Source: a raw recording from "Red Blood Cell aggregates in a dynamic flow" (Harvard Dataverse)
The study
The authors develop an automatic method to detect red blood cell aggregates in microchannel flow. Human cells in their own plasma are sheared by a co-flowing second stream.

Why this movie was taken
It is one of 30 recordings, one per condition (two samples, three hematocrits, five flow rates), made to compare detected sizes across conditions. This one is sample #11, 37 °C, 10% hematocrit, 5 µL/hr (lowest flow rate), listed shear rate 5.41/s. Transmitted light, 20X, one panel cropped to the blood layer; entraining fluid above, wall below, flow right to left (all inferred). Only the authors' processed version exists: tints code detected size in each frame, from indigo/blue (smallest) through cyan, green, yellow and orange to red (largest) (order inferred, limits unknown), not a stain or identity. Small black circles appear to mark centroids. Touching or overlapping cells may be tinted as one object, so a colour change need not mean binding or break-up. Motionless specks are probably dirt. 60 frames, 0.125 s apart, 0 to 7.4 s, subsampled from 160 frames/s; about 0.54 µm/pixel (inferred). Time since flow onset is unknown; no stimulus is recorded.

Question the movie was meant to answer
What sizes of cell groups are detected in the flowing blood layer under this condition, and how do they vary over time?

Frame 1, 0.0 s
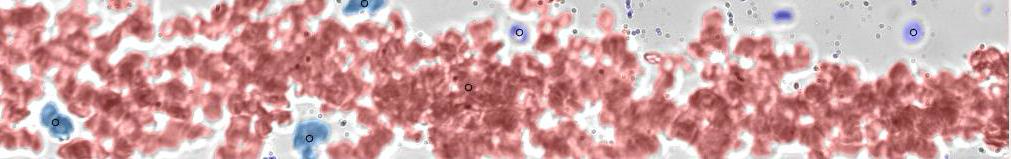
Human red cells here are suspended in their own plasma and dragged along a microchannel by a faster neighbouring stream. In plasma, fibrinogen and other large proteins are known to draw the discs together, by bridging or depletion, often face to face as rouleaux. These bonds are weak and reversible: low shear lets colliding cells stay attached, while higher shear pulls them apart, which is why blood thickens when it flows slowly. The movie asks what group sizes persist at the lowest flow rate, where the listed shear of about 5/s should favour aggregation.

At this moment the layer is heavily aggregated, or at least crowded: nearly all its cells form one network that the detector places in the largest size class, with a single centroid visible within it. Irregular plasma channels run through this network, and in the close-up cells abut and overlap around such gaps, as expected if attraction gathers cells and leaves plasma between them. Overlap through the depth of the channel could also join unbound cells, so the network need not be one bonded aggregate. Only a few small clusters lie apart in plasma pockets, and cell-sized objects, probably single red cells, sit in the entraining fluid beyond the layer's ragged edge.

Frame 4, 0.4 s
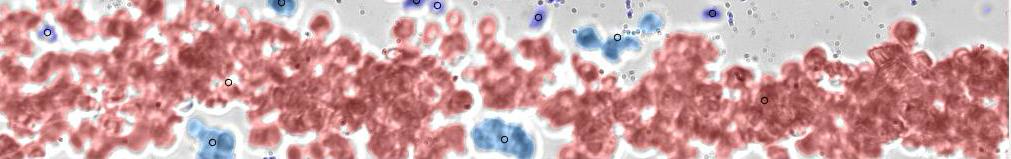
The cells travel downstream as a loosely connected network, and the network parts here: narrow plasma gaps in mid-layer line up at 0.3 s and join by 0.4 s into one open channel. The detector now marks two largest-class groups instead of one. The cells on either side keep their neighbours, so this is loss of a few thin contacts, not general dispersal.

Shear probably does this. Clusters at the edge near the entraining stream advance roughly 120–130 µm/s, against about 80 µm/s for the compact cluster near the wall, and that difference would stretch weakly held contacts. The wall-side cluster counts as separate by 0.1 s and stays compact as it drifts, suggesting stronger internal adhesion than its links outward. A group at the edge is counted separately, then joined, then separately again within 0.3 s. Such quick reversals support the earlier caution: some links may be mere touching or overlap, not attachment.

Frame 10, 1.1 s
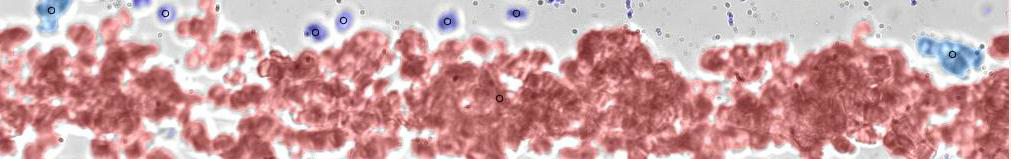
The cells reconnect across the channel that had opened, so the earlier split was temporary. A mid-size cluster in the gap is counted separately at 0.5 s, joins the upstream body at 0.6 s, separates again, then belongs to one network from 0.9 s through 1.1 s. A thin strand trailing from the downstream body spans the gap by 0.9 s. It may be an adhesive bridge, though simple contact or overlap would look the same.

The gap does not just close from both sides. The downstream body pulls ahead at roughly 180–220 µm/s, the gap cluster moves only 120–155, and a dense mass upstream comes on at about 240, rising to 330–370. Slow cells are therefore caught from behind, so crowding can enlarge detected size without new bonding. Meanwhile the stream itself speeds up: one free cell in the entraining fluid goes from about 110 to 165 µm/s, so the driving flow is probably rising.

Cells near the edge also pass slower single cells in the entraining fluid, probably at different depths. A striped stack at the layer's edge, visible from 0.4 to 0.6 s, looks like a rouleau and is better evidence of true aggregation.

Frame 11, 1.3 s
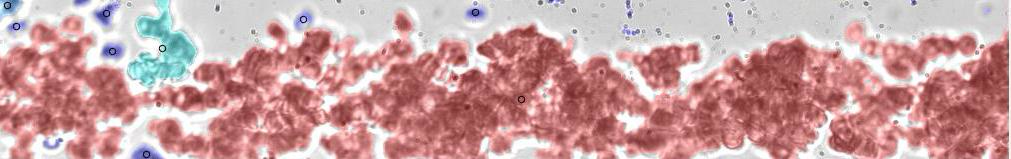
The cell layer keeps its large connected network, but its edge gains and loses members as neighbours move at different speeds. One irregular edge group at the downstream end, in contact with the network at 1.1 s, is now counted separately in a middle size class. Upstream, a small group appears to have joined the network as cells came into contact behind it.

Two single cells in the entraining fluid are also now counted with the network. Free cells advance about 175 µm/s, while the prominent dense mass upstream covers roughly twice that distance, so the advancing layer probably caught up with them. One interval of contact or overlap cannot show that plasma proteins have bonded them.

Downstream edge cells travel only about 190 µm/s, supporting the earlier idea of crowding from behind. Free cells and dense masses have both sped up again, so the driving flow is probably still rising; syringe-driven blood flows are known to be unstable at low rates (PMC7281095).

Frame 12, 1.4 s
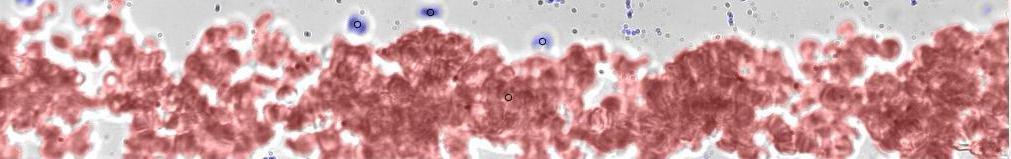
The cells rejoin into one detected network, mostly by being carried into one another. The irregular downstream edge group counted separately at 1.3 s is largest-class again, and the dense cluster in mid-layer closes on the cells ahead of it, narrowing their plasma gap. That cluster advances about 360–420 µm/s, twice as fast as the free cells beside it. The next dense mass moves only about 270, while a small edge group just ahead of it runs on at about 400, so cells there are being drawn apart as others are crowded together.

The single cells show how loose such contacts can be. One apparently absorbed at 1.3 s is probably the cell now counted alone, while a neighbour appears to have taken its place in the network. Both fit the free cells' roughly 200 µm/s, so the layer is probably sliding past them at another depth rather than binding them.

The looser cells and plasma gaps behind a dense cluster are arriving with the flow, not evidence that it broke up.

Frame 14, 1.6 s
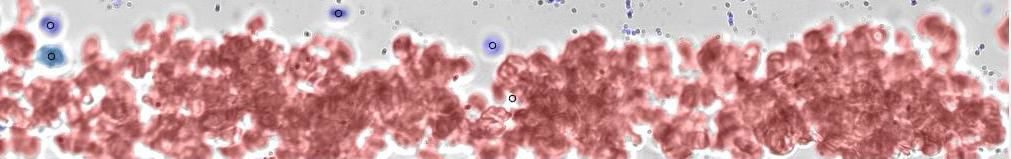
The layer stays one large detected network, but its dense masses no longer all close up. The mass in mid-layer advances roughly 300 µm/s and the one behind it about 250 µm/s, so the loose zone between them lengthens and its cells stand apart around plasma gaps. Thus crowding from behind, stressed earlier, is not constant; uneven flow probably also stretches the network, whose sparse contacts still join it for the detector. A deep notch ahead of the mid-layer mass at 1.5 s leaves only a narrow bridge toward the wall, yet the connection survives.

A free cell counted alone at 1.4 s appears to be included from 1.5 s, while continuing at about 200 µm/s as faster masses overtake it, so overlap remains likelier than binding. At the downstream edge, small cells or groups connected just before are now counted separately, probably because weak contacts or overlaps were lost.

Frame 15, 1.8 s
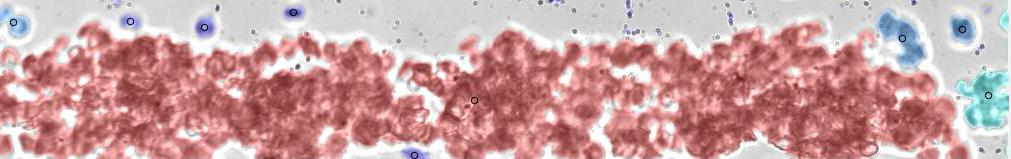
The layer remains one large detected network, but it loses members at its edge because it slides past slower cells there. The dense mid-layer mass advances about 340 µm/s and the one behind it roughly 300 µm/s. An upright group on that rear mass's edge moves only about 170 µm/s and is now counted separately, having kept its shape, so its own cells probably hold together better than they held to the layer.

Two single cells downstream, counted with the network at 1.6 s, are again counted alone while keeping to about 200 µm/s, like their free neighbours. This strengthens the view that such "joining" is mostly overlap or brief contact; firmly bound cells should have been carried along.

Behind the rear mass, a plasma gap and a compact, mid-size cluster come into view. The cluster was out of view before, so this may show uneven packing arriving with the flow rather than a break-up just witnessed.

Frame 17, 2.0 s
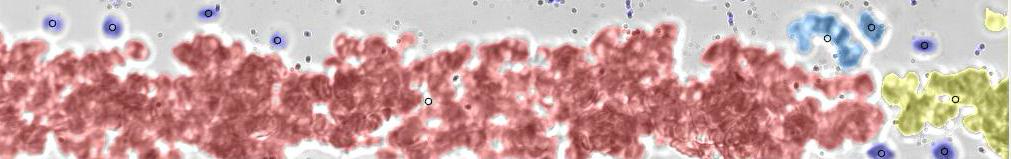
The layer compacts in its middle while its upstream tail lags. The plasma channel between the two dense mid-layer masses narrows and largely closes by 2.0 s, so crowding from behind resumes there. Meanwhile a projection on the rear dense mass advances about 300 µm/s against roughly 120–200 µm/s at the tail, slowest near the wall, and a deep notch opens behind it. Uneven transport is thus compressing one part of the network while stretching another.

The separated edge group keeps its cells and gains neighbours previously counted with the layer, forming an arch that travels only about 130–140 µm/s. Its persistence supports the earlier view that it coheres, although the arch may be partly overlap. A single cell behind it moves about 190 µm/s and has nearly reached it, still counted separately.

The incoming upstream cluster rises two size classes, probably because a neighbouring group makes contact and more of it enters view. Plasma still separates it from the layer.

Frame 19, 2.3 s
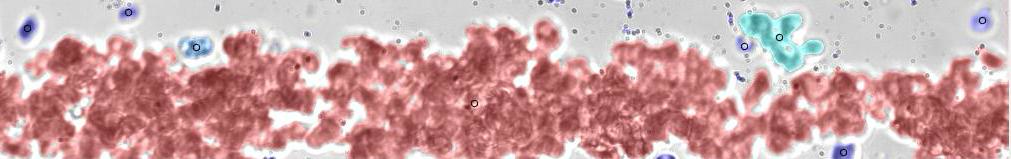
The cell layer is drawn out along its length while its tail picks up the cluster behind. Downstream masses advance roughly 300 µm/s, the middle about 240 µm/s and the tail only about 150 µm/s, so plasma spaces widen in mid-layer and a branching cleft opens behind the rear dense mass. The remaining links still join everything for the detector. The compaction noted before has thus given way to stretching. The upstream cluster touches the tail by 2.1 s and stays connected, so the layer regains length by contact, not necessarily by bonding.

The slow edge arch, moving about 100–120 µm/s, is briefly counted with the layer, then separately in a larger class. The single cell trailing it has caught up, and a faster second one, moving about 240 µm/s, probably has too. Such collisions are how low shear can build aggregates, but whether these cells stick remains to be seen. Downstream, a two-lobed edge pair, probably two cells, loses contact with the layer.

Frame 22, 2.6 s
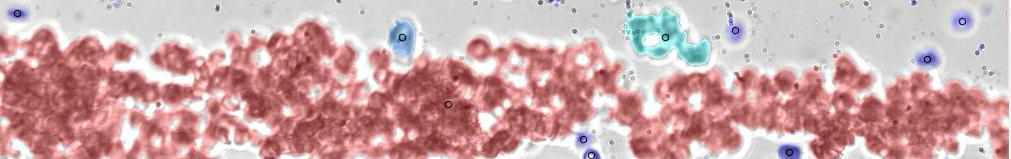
The layer keeps stretching along the flow without parting. Its dense middle advances about 260 µm/s but its tail only about 150–170 µm/s, so plasma gaps open in the rear part that was nearly continuous at 2.3 s. Downstream, another loose zone lengthens, leaving a narrow file of cells as one of several bridges. Uneven flow probably loosens contacts; links that survive could be adhesive, although overlap can also preserve detected continuity.

The edge arch gives better evidence of a cohesive group. It meets a single cell just ahead by 2.4 s, and the two travel together at about 160 µm/s while the group folds around a plasma space. A slower free cell, moving about 30 µm/s, instead emerges behind it, so they probably overlapped at different depths. The arch's faster travel now shows that its earlier 100–120 µm/s was not a fixed property.

A small edge group moving about 200 µm/s alternates between separate and network counts, so its contacts are brief or only apparent.

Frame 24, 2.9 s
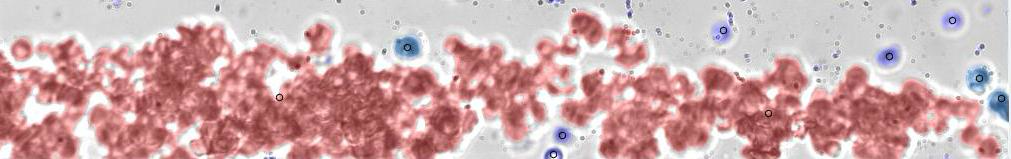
The stretched layer now parts at its thin mid-section. At 2.8 s the detector marks two largest-class bodies with a mid-size fragment between them. By 2.9 s the fragment has been taken into a largest-class group, probably the downstream one, but two groups remain.

Unequal transport probably drives the break: the downstream dense mass advances about 170–200 µm/s, the fragment only about 100–125 µm/s and the upstream body roughly 100–150 µm/s. The fragment's cells stay together while its outer links fail, so those were weakest, whether weak bonds or mere overlap. Its quick return again shows that detected size can change without cells binding.

The edge arch opens on its underside, then, moving about 130–140 µm/s, catches the slower fragment and loses its separate count. It has kept its neighbours, though this new contact is untested.

The dense middle has slowed from about 260 µm/s, further evidence that transport varies in time.

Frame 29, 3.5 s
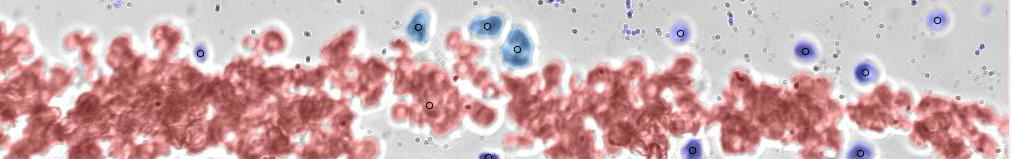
The edge arch comes apart, while the layer behind it stays mostly linked. Its top divides by 3.1 s, and by 3.5 s three small groups are counted separately. The leading one advances about 125 µm/s and the other two only 70–80 µm/s, so unequal drag probably peeled apart weak links. Each piece keeps its outline and may hold a few adherent cells. The earlier view of the arch as one cohesive group was therefore too strong: its links lasted about a second or were partly overlap.

Transport also slows throughout. The dense mass ahead of the mid-layer fragment falls from about 140–170 to 75–90 µm/s, the upstream body from about 115 to 75, and two free cells from about 45 to 25 and 85 to 55. Because unattached cells slow too, the cause is probably the driving flow.

The network rejoins, parts at 3.3 s beside the fragment, sheds its tail at 3.4 s and is whole again at 3.5 s, consistent with marginal contacts at its thin necks.

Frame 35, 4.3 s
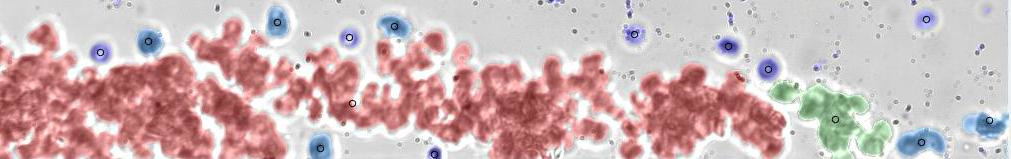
The layer is being sheared across its width, and its thin necks give way along its whole length. It parts beside the mid-layer fragment at 3.6 s; at 3.8 s the fragment is counted alone, and by 3.9–4.0 s three largest-class bodies stand apart, the fragment having joined the middle one. The rear mass is briefly separate at 4.1 s, yet by 4.3 s all but the tail are counted together again, so these breaks are marginal.

Unequal transport probably drives them. Edge groups advance about 65–105 µm/s and the dense masses about 65, but a small wall-side group that drops off the downstream body moves only about 30. The tail is drawn out the same way: its upper part, at 70–85, outpaces its wall-side end, at 30–38, and by 4.1 s it separates into a mid-size and a smaller group, both still separate at 4.3 s. A branching plasma cleft opens in the downstream body while its dense lobes largely keep their shape, so thin junctions look weaker than packed regions.

The leading arch remnants drift further apart, while the third is counted with the layer again. The slowing has levelled off, and one free cell even speeds up slightly, so the continued separation does not require faster overall flow.

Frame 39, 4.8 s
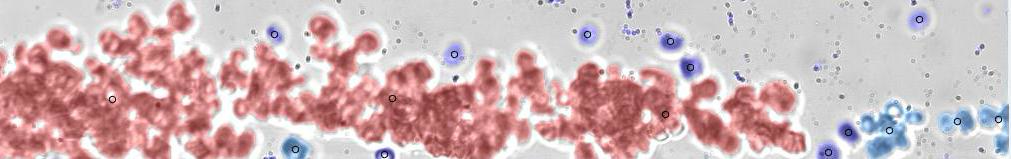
Shear across the layer continues, parting the cells in mid-layer while reuniting them at the tail. Edge cells near the entraining stream advance roughly 70–105 µm/s and the dense masses about 75, but wall-side cells only 25–40. By 4.8 s the network counts as three largest-class bodies: plasma notches deepen until they cut the thin necks between dense masses. Paired edge cells beside one cut keep their partners, again suggesting that sparse junctions fail first, whether as weak bonds or lost overlap.

The detached tail group sheds slow wall-side cells, then its faster upper part, at about 80 µm/s, reaches the rear mass, whose wall-side end moves about 50. By 4.8 s they are counted together, so the tail's break was temporary. Three edge groups, probably including the leading arch remnants, also regain contact with the layer.

Behind the tail, a faster loose chain runs onto a slower cluster; visible overlapping outlines mean this could be passing at another depth rather than binding.

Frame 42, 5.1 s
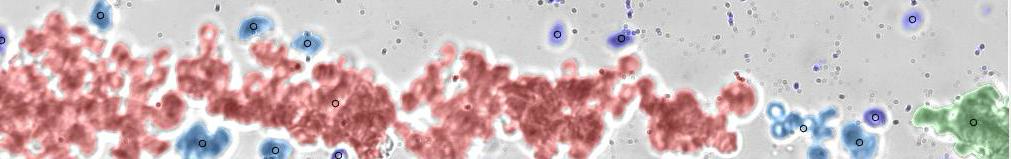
Shear across the layer is now sorting real attachment from overlap. Behind the tail, the loose chain runs over the slower cluster at roughly 125–170 µm/s against 35–45, and by 5.0 s the two are counted apart with the chain's outline intact. Their contact was therefore probably passage at different depths, not binding. A pale cell at the layer's edge likewise barely moves while the layer slides by and briefly counts it.

The three large bodies rejoin. The tail drops off at 4.9 s as a mid-size group and is reconnected by 5.0 s, so the necks are again marginal. Behind the middle dense mass, though, a plasma cleft opens and leaves mainly a wall-side connection. The dense masses have sped up to about 80–105 µm/s, while a wall-side group advancing only about 35 is shed by 5.1 s, as are edge cells.

The large group upstream gains size classes mainly because more of it enters view.

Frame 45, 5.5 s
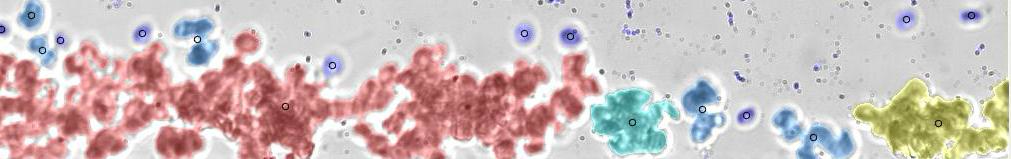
The layer's cells are being pulled apart at a neck, and what survives there looks like a rouleau. The cleft behind the middle dense mass cuts through by 5.3 s, leaving two large bodies. The body ahead advances about 100 µm/s and the one behind 75–80, so its trailing tip is drawn into a thin, cross-striped strand that rejoins the two for the detector by 5.5 s. The stripes suggest face-to-face discs, and a strand that lengthens under tension is probably adhesive, though overlap remains possible.

The tail mass loses its lagging rear lobe by 5.4 s, then its own contact with the layer by 5.5 s. The loose chain behind breaks by 5.3 s, so its intact outline earlier did not mean durable bonds; its front cells then catch the lobe and are counted with it.

Shear across the layer persists: a wall-side group moving about 35 µm/s is now counted in as faster cells reach it. The upstream cluster gains a class largely by entering view.

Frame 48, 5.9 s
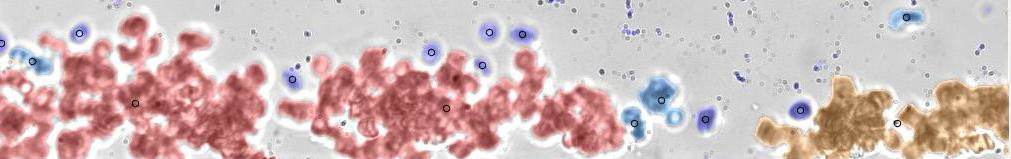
The layer's cells part at the rouleau-like strand, which gives way where it meets the downstream body. The body ahead advances about 85–90 µm/s, while the strand's side of the body behind moves nearer 50–65, so the link thins by 5.8 s and a plasma gap stands there by 5.9 s. A short stub stays with the rear body. One weak contact failing while the rest hold fits low-strength adhesion, but the strand's survival at 5.5 s was brief.

The tail group rejoins by 5.8 s. The upstream cluster, at about 100 µm/s, reaches the slow wall-side remains of the chain, moving about 35 µm/s, and is counted with them by 5.9 s. A single cell at its leading tip comes free while keeping about the same speed as the cluster, so little force can have held it there.

Far upstream in the entraining fluid, one free cell moving about 90 µm/s catches another that barely moves. They count as one object at 5.9 s, but such unequal speeds suggest different depths, so probably overlap rather than a new pair.

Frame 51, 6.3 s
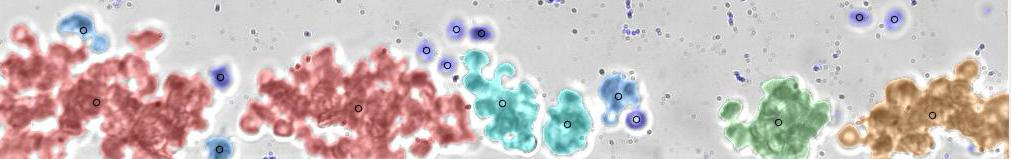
The free pair in the entraining fluid settles what its contact meant: one cell advances about 80 µm/s while the other barely moves, they coincide at 6.0 s and are apart by 6.3 s. They lay at different depths and did not bind. Behind the tail, two single cells likewise hold straight paths at about 90–100 µm/s past a cluster moving 60. Speed thus depends on depth as well as distance from the wall.

Real partings also occur. The upstream cluster, at about 90 µm/s, pulls away from the mass behind, at roughly 55–70, and plasma opens between them by 6.0 s. Its slower chain remnant is still counted with it. The layer's tail counts separately at 6.1 s and as two groups by 6.3 s. The gap within the tail is clear, but its front lobe still abuts the body ahead, so that loss of contact is marginal.

A wall-side group moving about 30 µm/s drops off the downstream body, consistent with continuing shear.

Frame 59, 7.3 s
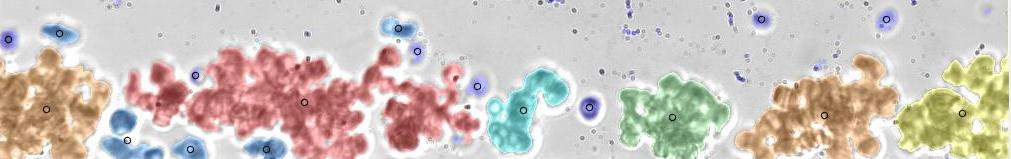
The layer's cells change partners here: shear peels cells from one body and delivers them to the next. At the trailing end of the downstream body, cells are drawn into a narrow strand at 6.8 s. Its lagging tip, moving about 35 µm/s against 50 for the body, is separate by 6.9 s and is counted with the body behind by 7.1 s. The stretched strand suggests weak adhesion; the new contact may be only touching.

In the tail, two lagging lobes meet, stay together and join the layer by 6.8 s. At 6.9 s the break comes further forward: the layer's own rear lobe parts from it with the pair still attached, rejoining by 7.0 s. By 7.3 s the thin strand to the pair has failed instead, so the weakest link shifts within a second. Upstream, the single cell that had run ahead of the compact cluster, then been counted with it, reappears alone from 6.4 s, moving about 70–85 µm/s against 57. It was passing, not leaving. Behind that, two masses part by 7.3 s, the rear one slower (33 against 43).

The faster free cell in the entraining fluid falls from about 64 to 48 µm/s, and the clusters slow too, again pointing to the driving flow. The downstream body drops a class largely by leaving view.

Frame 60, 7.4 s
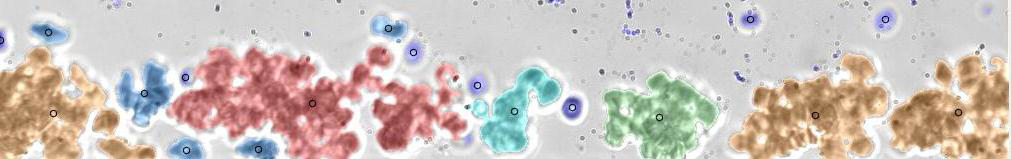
Cells at the leading end of the largest body separate as a small branched group, while cells nearer the wall join the body ahead. The branched group's rear and wall-side cells advance roughly 50–85 µm/s but its leading prongs only about 30, so it bunches up and a plasma gap opens behind it. This is a visible parting, though the varied speeds suggest that some of its cells overlap at different depths. A round cell moving about 65 µm/s meanwhile reaches the slower front body. With its wall-side neighbour it is now counted there, by contact that need not be adhesion.

Upstream, the compact clusters keep their outlines, and the last mass gains a class largely by entering view.

Across the movie, one near-continuous network gives way to groups from single cells to large masses. Arriving gaps and shear at thin necks both contribute. Packed regions are probably held by weak plasma-mediated adhesion, but detected size alone cannot separate that from crowding.

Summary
Human red cells in plasma attract one another weakly, as known from other work, so collisions at low shear can build rouleaux and looser clusters that flow also pulls apart. Here the cells began as a nearly continuous network with irregular plasma channels (0.0 s). Until 2.6 s, uneven transport alternately crowded and stretched it; brief splits, as at 0.4 s, soon closed. The stream was not steady: one free cell sped up from about 95 to 205 µm/s by 1.5 s and was back to 155 by 2.6 s. The network parted at a thin mid-section by 2.8 s, and an edge group that had seemed cohesive divided by 3.5 s. Dense masses slowed from as much as 350–420 µm/s (1.4 s) to about 65 (4.0 s), recovered to 80–105 (5.1 s) and slowed again to 45–60.

From about 3.6 s, faster edge cells slid past slower wall-side cells. Three large bodies stood apart at 3.9–4.0 s and again at 4.8 s, rejoining each time; a rouleau-like strand failed by 5.9 s. By 7.4 s separate groups of many sizes crossed the view. Thin necks usually failed while packed regions kept their shape, probably through weak adhesion. Arriving gaps also made the layer sparser: tinted cells fell from about two thirds of the view to two fifths.

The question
The movie answers this partly. Detected groups range from single cells to a network crossing the view. One largest-class network of about 30,000 µm² dominates at 0.0 and 1.6 s; two largest-class bodies are present at 2.9 s and three at 3.9–4.0 and 4.8 s. At 5.1 s one large network remains beside smaller groups, and at 7.4 s the largest group is about 5,000 µm². The largest class seems to begin near 3,700 µm². The trend is toward more separate groups, with frequent rejoining, and the largest group shrinks largely in step with how much of the view cells cover.

True aggregate sizes remain unclear: overlap joins unbound cells, as the same group reports for a similar 60-µm-deep channel (PMC6053157), and the view's ends truncate groups. New groups also enter, so the trend is not purely break-up. In single recordings of this sample at 7.5 and 20 µL/hr, largest groups are mostly smaller, but coverage is mostly lower too, so flow rate and cell density are not separated. In that related study, 10% suspensions formed larger aggregates below 10/s.

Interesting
1. The layer became more fragmented although its cells slowed, whereas lower shear should favour aggregation. Sparser blood did arrive, which may be enough; speed may also not track local shear. Free cells rose and fell in speed too, so the driving flow probably varied; syringe-driven blood flow is known to be unstable at low rates (PMC7281095). Test: hold flow steady, measure velocity profiles and local hematocrit, and follow the same groups downstream.

2. A cross-striped strand lengthened and rejoined two bodies at 5.5 s, then failed at one end by 5.9 s. Rouleau contacts may be uneven in strength, with failure at the weakest. Moderately sure; overlap remains possible. Test: higher magnification at 160 frames/s, comparing plasma with fibrinogen-depleted plasma or buffer.

3. Some free cells in the entraining fluid moved slower than the dense masses, and one barely moved as another passed it (5.9–6.3 s). That slow cell had itself slowed from about 25 to 8 µm/s and kept drifting, so it was not firmly stuck; it may have settled near the channel floor. Different depths are likely, settling is a guess. Test: depth-resolved imaging, density-matched fluid and a non-adhesive coating.

